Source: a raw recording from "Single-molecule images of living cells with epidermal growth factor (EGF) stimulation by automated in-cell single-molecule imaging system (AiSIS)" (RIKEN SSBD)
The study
An automated microscope found, focused and imaged serum-starved CHO-K1 (Chinese hamster ovary) cells expressing human EGF receptor tagged with GFP, while a robot added EGF (up to 60 nM) or mock solution. These details come from the group's paper on the system.

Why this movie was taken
It is one of a set with one short movie per well from the inner 60 wells of a 96-well plate (33 available), collected to record receptors under automated imaging. This well's treatment, EGF dose and time since addition are unknown; "AD" in the file name may mean after addition. No addition is recorded during the movie. Grey is EGFR-GFP in the basal membrane, by TIRF with 488 nm light (label and optics inferred). A spot may be one receptor, a cluster or unresolved neighbours. One field, 37 µm across (0.072 µm per pixel); 100 consecutive frames, 33 ms apart, 0 to 3.3 s. Frames are 8-bit, lightly smoothed, with fixed contrast, no time binning and no bleaching correction; the brightest spots may be clipped, and brightness cannot be compared between movies.

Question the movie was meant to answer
How are EGFR-GFP spots distributed on the basal membrane, and how do their positions, number and brightness behave over 3.3 s?

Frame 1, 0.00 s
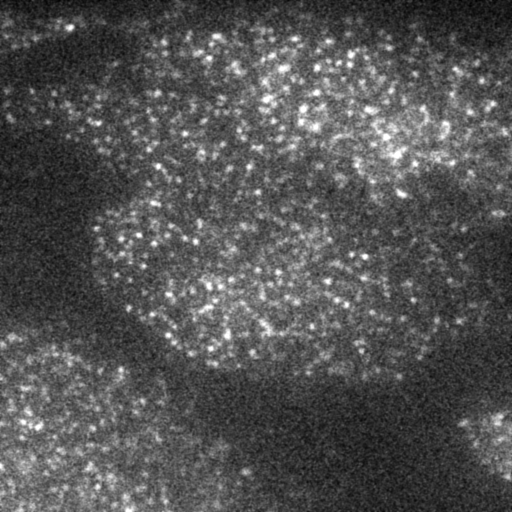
CHO cells have little or no EGFR of their own, so the receptors seen here are essentially the introduced human EGFR-GFP, a single-pass receptor kinase sitting in the plasma membrane pressed against the glass. In other work, unliganded EGFR diffuses as monomers and some preformed dimers; EGF stabilises dimers, the kinases phosphorylate each other's tails, adaptors such as Grb2 bind, and receptors slow, cluster and enter clathrin-coated pits. The movie probes the fast part of this life, how receptors move, meet and fade over about three seconds, too short to follow a full round of endocytosis.

At the start, several cells hold receptors across their basal membranes as dense diffraction-limited spots, with receptor-poor gaps where no membrane lies close to the glass. The spots differ widely in brightness, so they probably range from one or a few receptors to clusters or unresolved neighbours. Spots crowd over a diffuse haze in the upper part of the central cell area, perhaps because membranes overlap or adhere more closely there, or because receptor lies in vesicles just above. Some spots line the lower cell margin. A single frame cannot separate mobile from trapped receptors, and clusters alone do not show that EGF is bound.

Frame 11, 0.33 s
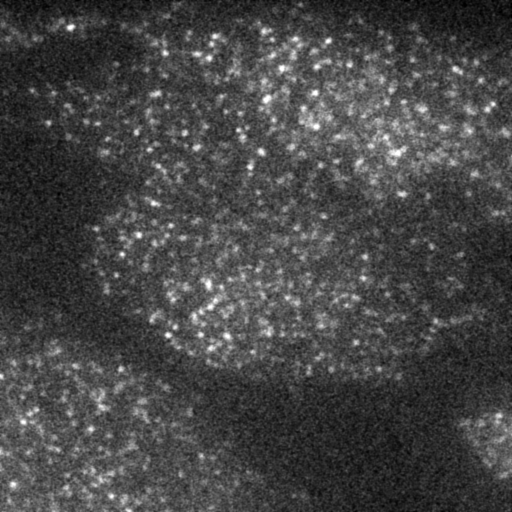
The receptors behave as at least two populations. Some spots hold their places throughout: the bright one on the upper-left strip of membrane, several in the crowded upper region, and a few near the left and lower margins of the central cell. These are probably receptors confined by the cortical actin skeleton, held in clusters or sitting in coated pits. About 70% of the brightest quarter of spots still have a spot within 0.15 µm of their first position after a third of a second, against about 30% of the dimmer half, though flicker near the detection limit exaggerates the difference. The cell outlines stay put, so this is receptor movement and not cell movement. In other CHO cells, mobile EGFR diffuses at roughly 0.1-0.4 µm²/s (PMC6650801), enough to cover about half a micrometre in this time and lose its identity in such a crowd.

Bright spots are also fewer across the cells. GFP bleaching is the likeliest cause, with internalisation too slow to explain so widespread a loss. Below the crowded region, two dim spots about 0.5 µm apart draw together by 0.13 s into one compact spot nearly twice as bright, beside a stationary neighbour. Two receptors have probably come within the resolution limit; dimerisation, shared trapping and a chance meeting would look the same.

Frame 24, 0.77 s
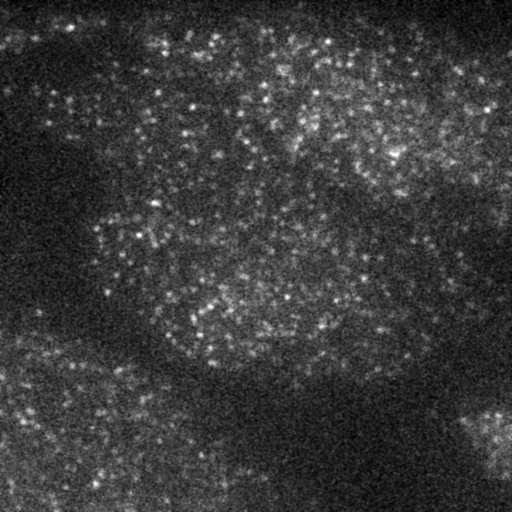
The long-lived receptor sites keep their positions while the mobile pool goes on reshuffling around them. The bright spot on the upper-left strip, two near the left margin of the central cell, a short row by its lower-left margin and a bright cluster low in the crowded region all stay put. Surviving two or more diffusion times in place strengthens the case for confinement, though not for any one cause: actin corrals, coated pits and stable clusters remain possible.

Spots and haze fade together in separate cells, as expected if GFP is bleaching; diffusion alone would only redistribute receptors, and several stationary spots that keep their brightness argue against weaker excitation. Below the crowded region, the merged spot comes apart at 0.37-0.40 s into two dimmer spots about 0.75 µm apart; one remains nearby through 0.77 s while the other fades or wanders off. The two receptors thus stayed together for only about a quarter of a second, which fits a passing encounter or a short-lived dimer better than a stable complex. Their stationary neighbour is clearly dimmer by 0.77 s. Several persistent spots have also dimmed in place, probably as some of their GFPs bleached, so a fainter spot need not mean a cluster has come apart.

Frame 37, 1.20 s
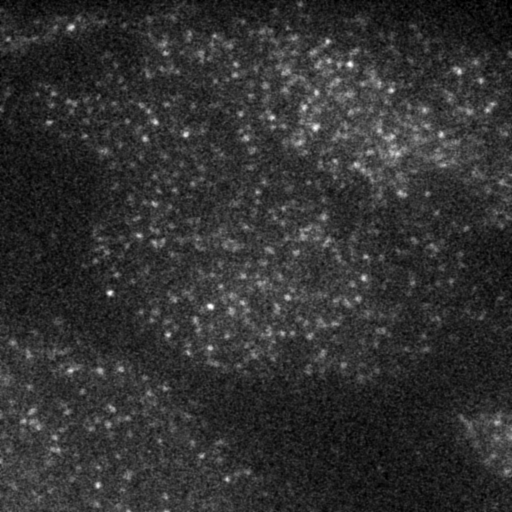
The confined receptor sites now change individually against the general fading. At the left margin of the central cell, a spot already in place roughly doubles its total signal between 0.75 and 1.03 s, stays bright through 1.13 s and remains within about 0.2 µm of where it brightened. Bleaching cannot brighten a spot, so this site probably captured a diffusing receptor or drew its membrane closer to the glass; recovery of a dark GFP is also possible. EGF-driven dimerisation is not needed to explain it.

Other sites lose signal. Near the upper left of the same cell, an elongated spot dims between 0.90 and 1.00 s and stays dim in place, as if some of its GFPs bleached or one of two unresolved receptors left. In the short lower-left row, the upper member becomes prominent and persists while its neighbours fade by 1.20 s; a merger is possible, but separate losses would look much the same. Elsewhere mobile receptors keep reshuffling, and the cell outlines hold.

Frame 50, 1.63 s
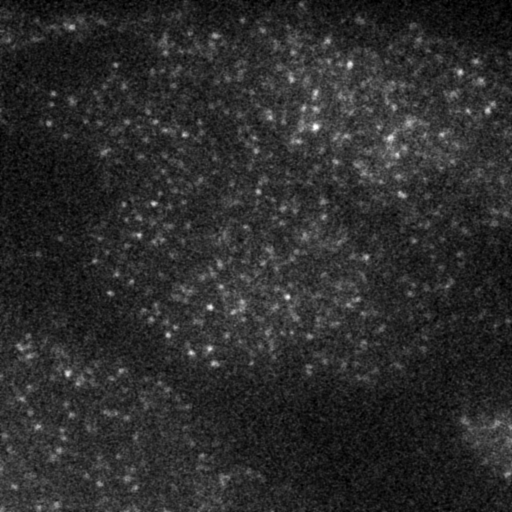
Receptors gather and thin out locally around sites that otherwise hold still. Low in the crowded region, a few neighbouring spots brighten into a short row at 1.27-1.33 s, draw into a compact patch by 1.40-1.50 s, then fade to two main spots by 1.63 s. Mobile receptors probably piled up briefly around the sites noted earlier and then dispersed or bleached; a small membrane shift toward the glass could also contribute. So brief a gathering suggests transient trapping more than a growing coated pit, which in other work takes tens of seconds to mature.

Single sites behave differently. Two bright spots above this patch and one just below the crowd stay fixed. The left-margin site that had gained signal at 0.83-1.13 s gives about half of it back by 1.35 s, stretching at 1.27-1.33 s into two adjoining spots 0.3-0.4 µm apart before a dimmer spot remains. Two unresolved emitters therefore probably separated within a shared small area, with one then lost or bleached, so the gathering lasted only about half a second. Nearby, the lower-margin group strengthens by 1.63 s, probably through receptor arrivals, despite the general fading.

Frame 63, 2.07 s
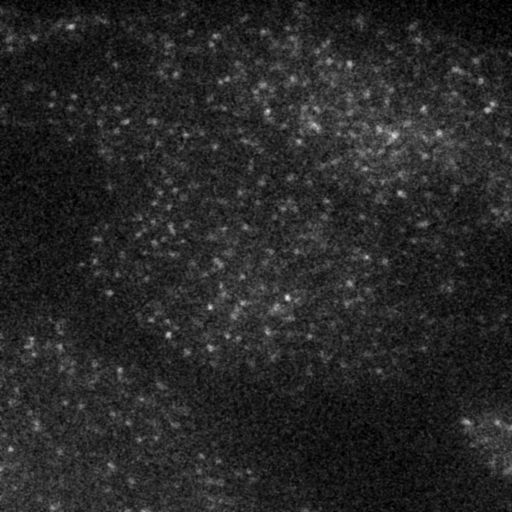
A single confined site now loses about half its signal within roughly 0.13 s, suggesting that few fluorescent receptors made up its brightest part. The bright spot on the left side of the crowded upper region holds its place and brightness through 1.87 s, stretches at 1.90-1.93 s, and by 2.00 s is a fainter, elongated remnant at the same place. The fall is spread over several frames, so two or more bleaching events in quick succession, or a bright unresolved receptor spreading away from its neighbours, explain it better than one GFP switching off. Endocytosis is not required, and the remnant argues against the whole site having left the membrane.

Other sites keep their receptors: the upper spot of the patch low in the crowd stays prominent from 1.70 s, and the spot just below the crowd, plus two in the lower half of the central cell, stay fixed. The lower-margin group that had strengthened by 1.63 s is weaker again, so any receptor gain there was brief or was overtaken by bleaching. Between these sites the dim, mobile receptors keep changing places, while overall fading continues.

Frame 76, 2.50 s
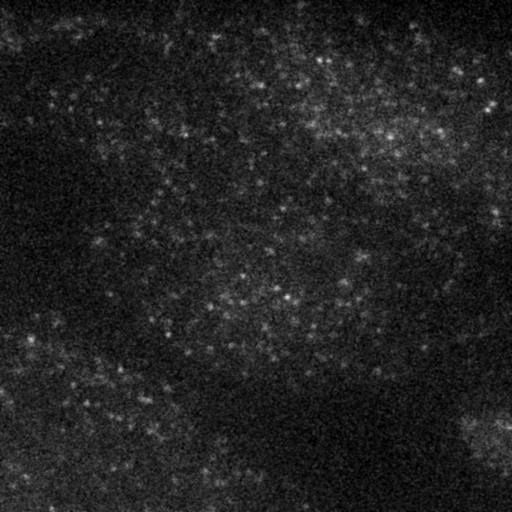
A wandering receptor now settles beside a confined one. In the upper crowd, one spot has held its place and brightness since the early frames. A second lingers to one side, moves about half a micrometre between 2.33 and 2.47 s, and stops about 0.7 µm from the first, where it is still distinct at 2.50 s. The two are too far apart to be a dimer, so the newcomer probably met its own trap or reached the same small stretch of restraining cortex.

Other sites are losing fluorescent receptors. On the upper-left strip, the spot that has held its place since the start weakens by 2.20 s and is lost in haze by 2.50 s. On the left side of the crowd, a spot that became bright only about 2.03 s vanishes between 2.20 and 2.27 s, a stay of about 0.2 s, and the one just below the crowd has nearly vanished. Scattered losses while the membrane stays put fit bleaching best; release or internalisation of single receptors cannot be excluded.

A small group near the upper edge of the lower-left cell becomes one compact, bright spot by 2.37 s and stays bright, probably as its receptors drew together. The pair near the upper-right margin and the bright spot in the lower central cell stay confined.

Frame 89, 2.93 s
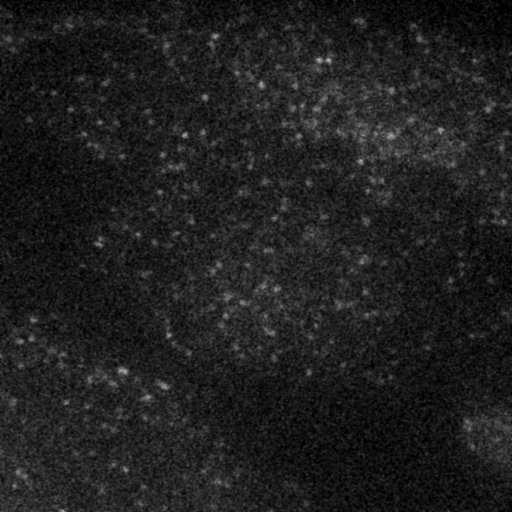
Confined receptor sites keep turning over one by one while the mobile pool reshuffles and fades. The bright spot in the lower central cell goes out in two similar steps: it falls to about half between 2.57 and 2.67 s, holds that level to about 2.80 s, and is gone by 2.87 s. Two GFPs bleaching in turn at one site would give this pattern, so probably two receptors were held there; release of each is possible, and nothing shows whether they were a dimer. At the upper-right margin the pair fades unevenly, one member dimming by 2.80 s while the other stays resolvable longer.

In the lower-left cell, the compact spot noted at 2.37 s is weaker by 2.73 s, with separate dimmer spots around its place by 2.93 s. That suggests its receptors were held only briefly. Farther along that cell's edge, a site with receptor signal in place since before this interval keeps about the same brightness, so it needs no new capture.

The two spots in the upper crowd keep their spacing at 0.68 µm, the newcomer now as steady as the resident, and one at the upper left of the central cell stays fixed. Nearby receptors therefore experience very different restraint on the same membrane.

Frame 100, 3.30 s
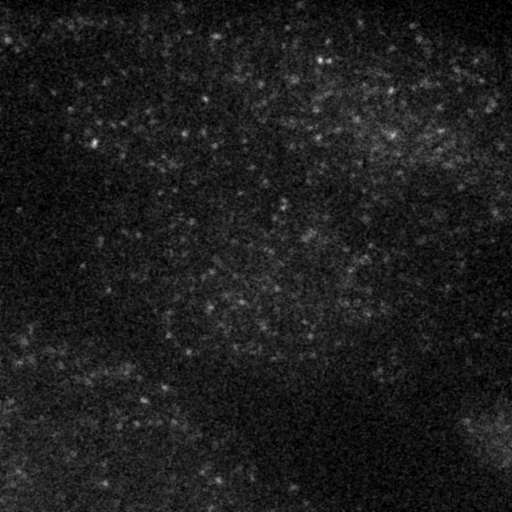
Confined receptor sites still gain and lose signal independently as the record ends. At the upper-left margin of the central cell, a dim spot that appears at about 3.07 s at least doubles from 3.17 s and is among the brightest by 3.30 s. Bleaching cannot explain this gain, so receptors probably gathered there or the membrane moved nearer the glass, but it is too recent to call stable. In the lower-left cell, the bright edge site weakens from 3.00 s and leaves only diffuse signal, consistent with release or bleaching of receptors it had held.

The 0.7 µm pair in the upper crowd persists, as do single spots at the upper left of the central cell. In that cell's middle, a second spot joins a long-held one at about 3.00 s, roughly 0.5 µm away, and both stay. Dimmer receptors keep rearranging between them. Some of the longest-held sites are nearly as bright as at the start, although total signal in the cells has fallen to about a third. The fading is therefore a loss of fluorescent receptors one site at a time, most likely by bleaching, and not weaker light or lost focus. Over 3.3 s, the membrane thus shows a mobile pool, transient gatherings and long-held sites. None of this establishes whether EGF is bound.

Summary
CHO-K1 cells carry EGFR-GFP in the membrane against the glass, where diffusion continually mixes receptors while cortical actin, coated pits or clusters can hold some in place. At 0.00 s the receptors formed dense spots of unequal brightness over haze, most crowded in the upper part of the central cell area. By 0.33 s many dim spots had rearranged while most bright ones stayed put, so at least two mobility classes were probably present. Signal in the cells fell to about a third by 3.30 s. Some long-held spots kept their brightness, so the light and focus held and GFP bleaching best explains the loss.

Individual sites departed from that trend. Below the crowd, two spots merged by 0.13 s and parted at 0.37-0.40 s. A left-margin spot doubled its signal by 1.03 s and halved by 1.35 s, receptors gathered low in the crowd at 1.40-1.50 s and thinned by 1.63 s, and one bright site halved over 1.87-2.00 s. A moving spot settled 0.7 µm from a resident one at 2.47 s, and a bright spot in the lower central cell went out in two steps (2.67 and 2.87 s). An upper-left-margin spot strengthened from 3.17 s. Cell outlines held, and no stimulus response or endocytosis could be identified.

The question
The movie answers this partly. Receptors are spread unevenly across the basal membranes: crowded in the upper region, lining parts of the lower-left margin, and sparse where membrane is not close to the glass (0.00 s). Positions are mixed: some 75 sites show a spot within about 0.2 µm of one place in over 80% of frames, including one at the upper left of the central cell, while most dim spots cannot be matched after 0.33 s. Detectable spots halve, from about 680 to 340, with scattered local gains (0.83, 2.37, 3.17 s). Receptor number, diffusion coefficients and dimer fraction are not established, because crowding, bleaching and possible clipping intervene. With dose and timing unknown, EGF's effect cannot be judged.

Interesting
1. Receptor spots meet and part, or settle near one another, within fractions of a second (0.13-0.40 s; left margin, 0.75-1.35 s; upper crowd, 2.33-2.47 s). They may share transient traps. The events are clear, but receptor capture is only moderately likely, since membrane approach or GFP recovery could mimic the gains. Imaging a separate membrane dye alongside sparsely labelled, tracked EGFR, with and without mild actin disruption, would test this.

2. Some receptors hold position at the central cell's lower-left margin, one through 3.30 s. Adhesion-linked cortex or coated pits might restrain them there. Persistence is fairly sure, the cause unknown. Co-imaging paxillin and clathrin, then perturbing each, would separate these.

3. Haze outlasts bright spots in every cell: by about 3.2 s mean signal is at 30-41% of its start, while spot contrast is at 15-23%. That is expected if the brightest spots hold several GFPs that bleach one by one, so receptors lying deeper, in weaker light, are possible but not required. Confidence is moderate. Counting bleaching steps per site and varying the TIRF angle would separate these.

